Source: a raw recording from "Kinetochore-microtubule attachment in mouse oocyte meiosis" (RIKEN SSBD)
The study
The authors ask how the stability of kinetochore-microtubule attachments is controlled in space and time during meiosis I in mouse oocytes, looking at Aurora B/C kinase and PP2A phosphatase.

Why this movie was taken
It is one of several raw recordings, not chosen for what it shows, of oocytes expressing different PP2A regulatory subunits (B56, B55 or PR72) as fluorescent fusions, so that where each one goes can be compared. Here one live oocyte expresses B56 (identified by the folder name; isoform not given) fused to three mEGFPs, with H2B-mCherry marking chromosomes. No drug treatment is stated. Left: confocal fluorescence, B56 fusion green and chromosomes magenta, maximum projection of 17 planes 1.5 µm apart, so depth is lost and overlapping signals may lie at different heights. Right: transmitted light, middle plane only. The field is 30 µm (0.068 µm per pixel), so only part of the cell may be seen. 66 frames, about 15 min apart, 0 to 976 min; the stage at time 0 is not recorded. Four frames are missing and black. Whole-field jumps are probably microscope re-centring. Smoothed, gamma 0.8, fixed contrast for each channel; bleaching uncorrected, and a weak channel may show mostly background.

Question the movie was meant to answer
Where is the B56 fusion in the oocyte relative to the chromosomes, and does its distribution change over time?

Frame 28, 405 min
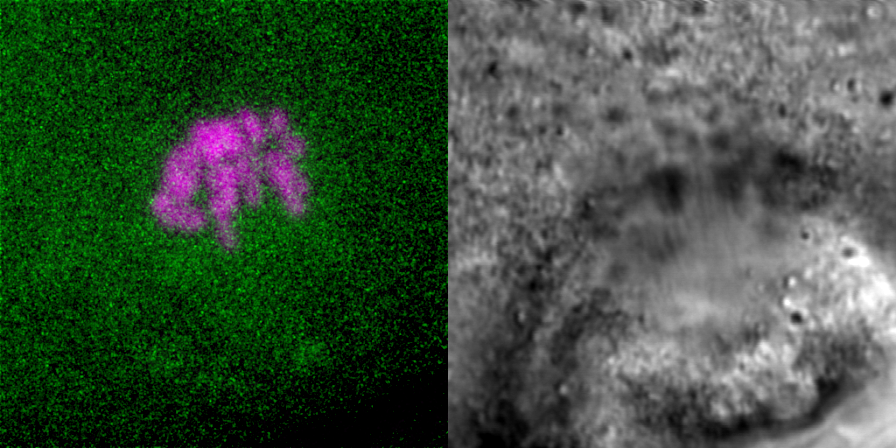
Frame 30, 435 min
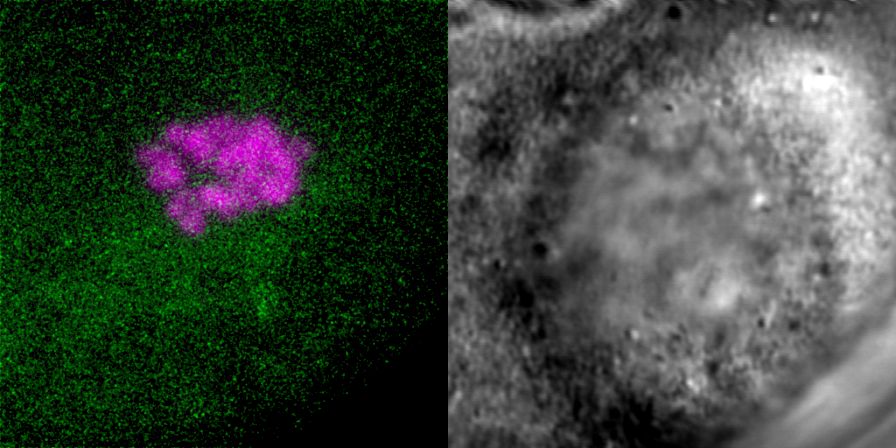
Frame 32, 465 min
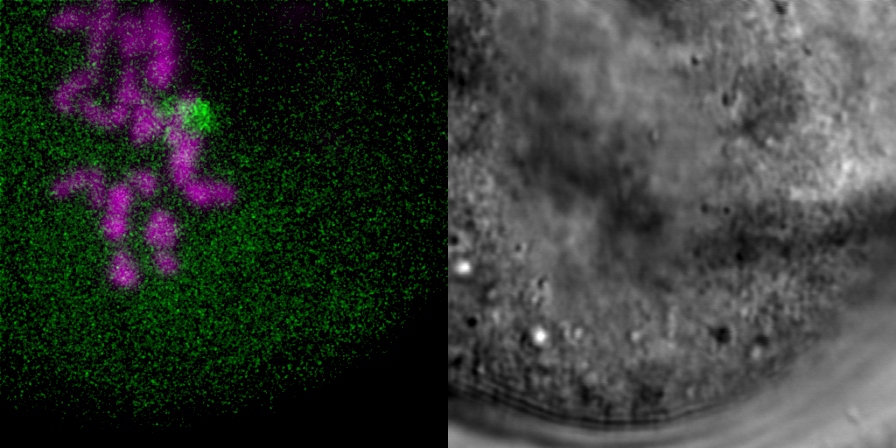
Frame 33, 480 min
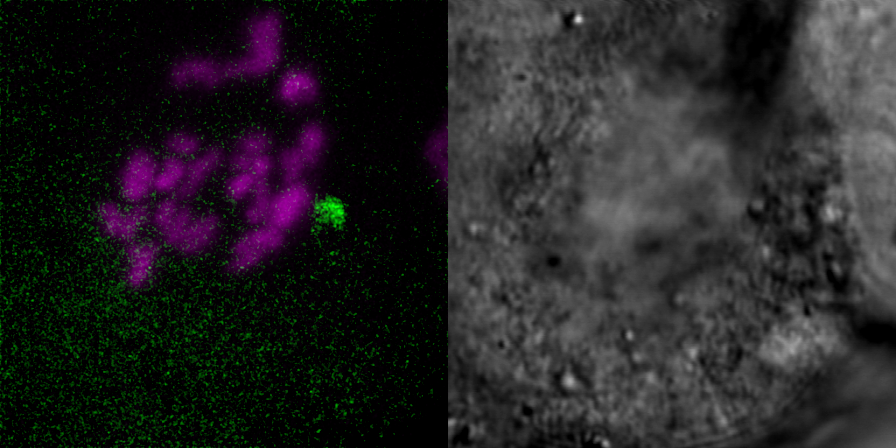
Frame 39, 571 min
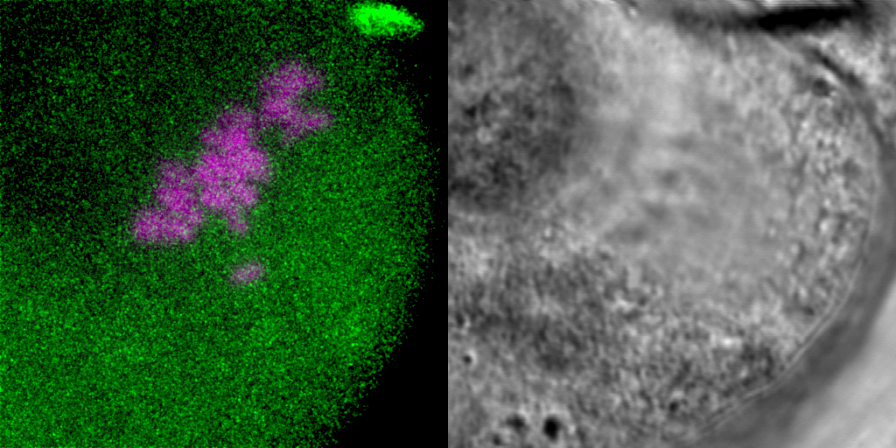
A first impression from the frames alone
The B56 fusion builds a bright compact body after anaphase I, probably the midbody. Seen: a faint fibrous B56 patch lies between the separating sets at 390 min. It is compact by 435 min, several times the cytoplasmic level at 465 min, and stays bright at 480-526 min while the cytoplasm is dim. It moves to the oocyte-polar body cleft by 556-571 min. This is the one strong, lasting B56 concentration in the movie, at a site the background does not mention. Known from other work: B56 binds the centralspindlin protein Cyk4 in other cells, and mouse oocytes form a midbody here. Inference: PP2A-B56 is loaded late, mostly an hour or more after anaphase onset, so it may act in midbody maturation or abscission and not in forming the midzone. Continuity is imperfect, because the patch is not visible at 450 min.

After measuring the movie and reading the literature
B56 phosphatase subunit at the polar-body midbody
In three of four mouse oocytes expressing a glowing version of the phosphatase subunit B56, a bright spot or crescent a few micrometres across appears about 30-90 minutes after the chromosomes part, near where the egg and its first polar body separate, which fits B56 collecting at the midbody, although no midbody marker was imaged.

Three tests come first because they could not be run: no midbody marker, no mEGFP-only oocyte, and no control oocyte with its cleft in view an hour or more after anaphase. The midbody reading below is therefore inferred from place, phase and shape.

When a mouse oocyte finishes meiosis I it pinches off a small polar body, joined for a while by a midbody. Does the PP2A subunit B56 collect there?

A body is certainly present. In the main movie a compact green object is there in 8 of 8 frames from 465 to 571 min, with contrast 149-238 grey levels against at most 46 in frames 1-24. It has little red once clear of chromosomes, and by 556-571 min it lies at the cleft. The faint patch at 390-435 min is not secure: its signal-to-noise of 6-11 is matched by spots in frames 24-26. Growth and ratios cannot be quoted, because the display clips both ends and brightness swings with depth. The maximum projection cannot create the body, but it hides its height and can turn a ring into an arc.

It repeats in 3 of 4 B56 oocytes: main, L19 and L16, first seen 30-90 min after anaphase. In L19 it is a crescent, then a V, until at least 706 min, with chromosomes overlapping at 496-541 min. It was not seen in L3, where the field leaves the cleft. It was absent in 1 of 1 dividing B55 oocyte, whose cleft was surely in view only early. The PR72 oocyte did not divide. Selectivity for B56 is not shown.

Midbody recruitment fits best, about 80%. In HeLa cells a B56 sits at the midbody with Cyk4, which binds it after Plk1 phosphorylation (PMC5586252). Mouse oocytes form a midbody with a centralspindlin cap, then a remnant (PMC10654508). The cap itself is less sure: one oocyte shows a crescent, its bend changes direction and outlasts the published cap.

Late loading, about 35%, rests on one oocyte. L19 has no midzone excess at anaphase (0.195 against 0.183); L16 has one (0.013 against 0.003), though clipped; B55 L18 also has one (0.199 against 0.149). A role in maturation or abscission is untested.

The source paper could not be read; its abstract covers kinetochores only. Searches of titles and abstracts found no report of B56 at the oocyte midbody. What is new is the cell type and the live timing of a known localisation.

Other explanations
1. Centralspindlin cap specifically, rather than ring, arms or remnant: about 25%. For: crescent in L19, 1 of 3 positive oocytes. Against: main and L16 look like blobs or bars; the L19 bend points mainly left at 480-541 min and mainly down at 631-691 min, and which side is polar body is inferred; the bend outlasts the published cap; a tilted ring projects as an arc.
2. Non-specific trapping or aggregation of an overexpressed triple-mEGFP fusion in the bridge: about 12%. For: no mEGFP-only control, and the dense midbody can trap protein. Against: weakly, no body in B55 L18 (0 of 1, cleft in view only early).
3. Debris, vesicle or autofluorescence: about 5%. Against: 3 oocytes at the same phase, almost no red when clear of chromosomes.
4. Projection, focus or display artefact creating the body: under 3%. A maximum projection cannot make a local green excess, but it can place it over the cleft or chromosomes at another height, turn a ring into an arc, and hide it when it leaves the 24 um stack.
5. Chromosome- or kinetochore-bound B56: about 3%. Against: clear of chromosomes in main frames 34-39 and L16 frames 35-39. For: L19 frames 34-37 overlap chromosomes.

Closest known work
Nearest, PMC5586252 (opened, passages): HeLa; PP2A A, C and B'gamma1 at the midbody dark zone and bulge like Cyk4; Plk1-phosphorylated Cyk4 binds B'. Same: a B56 at the midbody. Differs: mitotic human cells; function placed in furrow ingression and RhoA control. Left as new: B56 at the meiotic midbody of a mouse oocyte, live, with its timing.
PMC10654508 (opened): mouse oocyte midbody, MKLP1/RACGAP1 cap toward the polar body, then a remnant. Same: cell, stage, site. Differs: no B56 localisation in the passages read.
PMC7072534 (opened, passages): PP2A-B56 in mouse oocyte meiosis I; the passages returned concern kinetochores, cohesion and the checkpoint, not a midbody pool.
Bastos et al. 2014 (KIF4A and PP2A-B56 at the anaphase central spindle): citation only, not found, not read.
PMC12357305, PMC7108865, PMC6398977, PMC4652202, PMC5432312: openings only.

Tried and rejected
Growth rate: rejected, saturation up to 36-58% of body pixels in the brightest frames, depth changes, edge cuts. Body-to-cytoplasm ratio: rejected, black clipping. Frames 27-30 as a proven precursor: rejected, within the range of other spots in frames 24-26. Cap orientation in L19: not usable, the direction changes and the polar-body side is inferred. Intensity comparison of B55 with B56: rejected, contrast set per movie. PR72 L11 as a control: rejected, no anaphase. B55 L18: weak control only. L3 as a counter-example: mostly untestable. L16 frame 30 has a dim spot (0.05, signal-to-noise 21) on a near-black background, not interpreted. A folder /data/other8 was visible but not opened by me through the tool, and was not used. Five movies opened; B55 L1 and PR72 L6 not opened. No tool calls were left for a further test at revision.

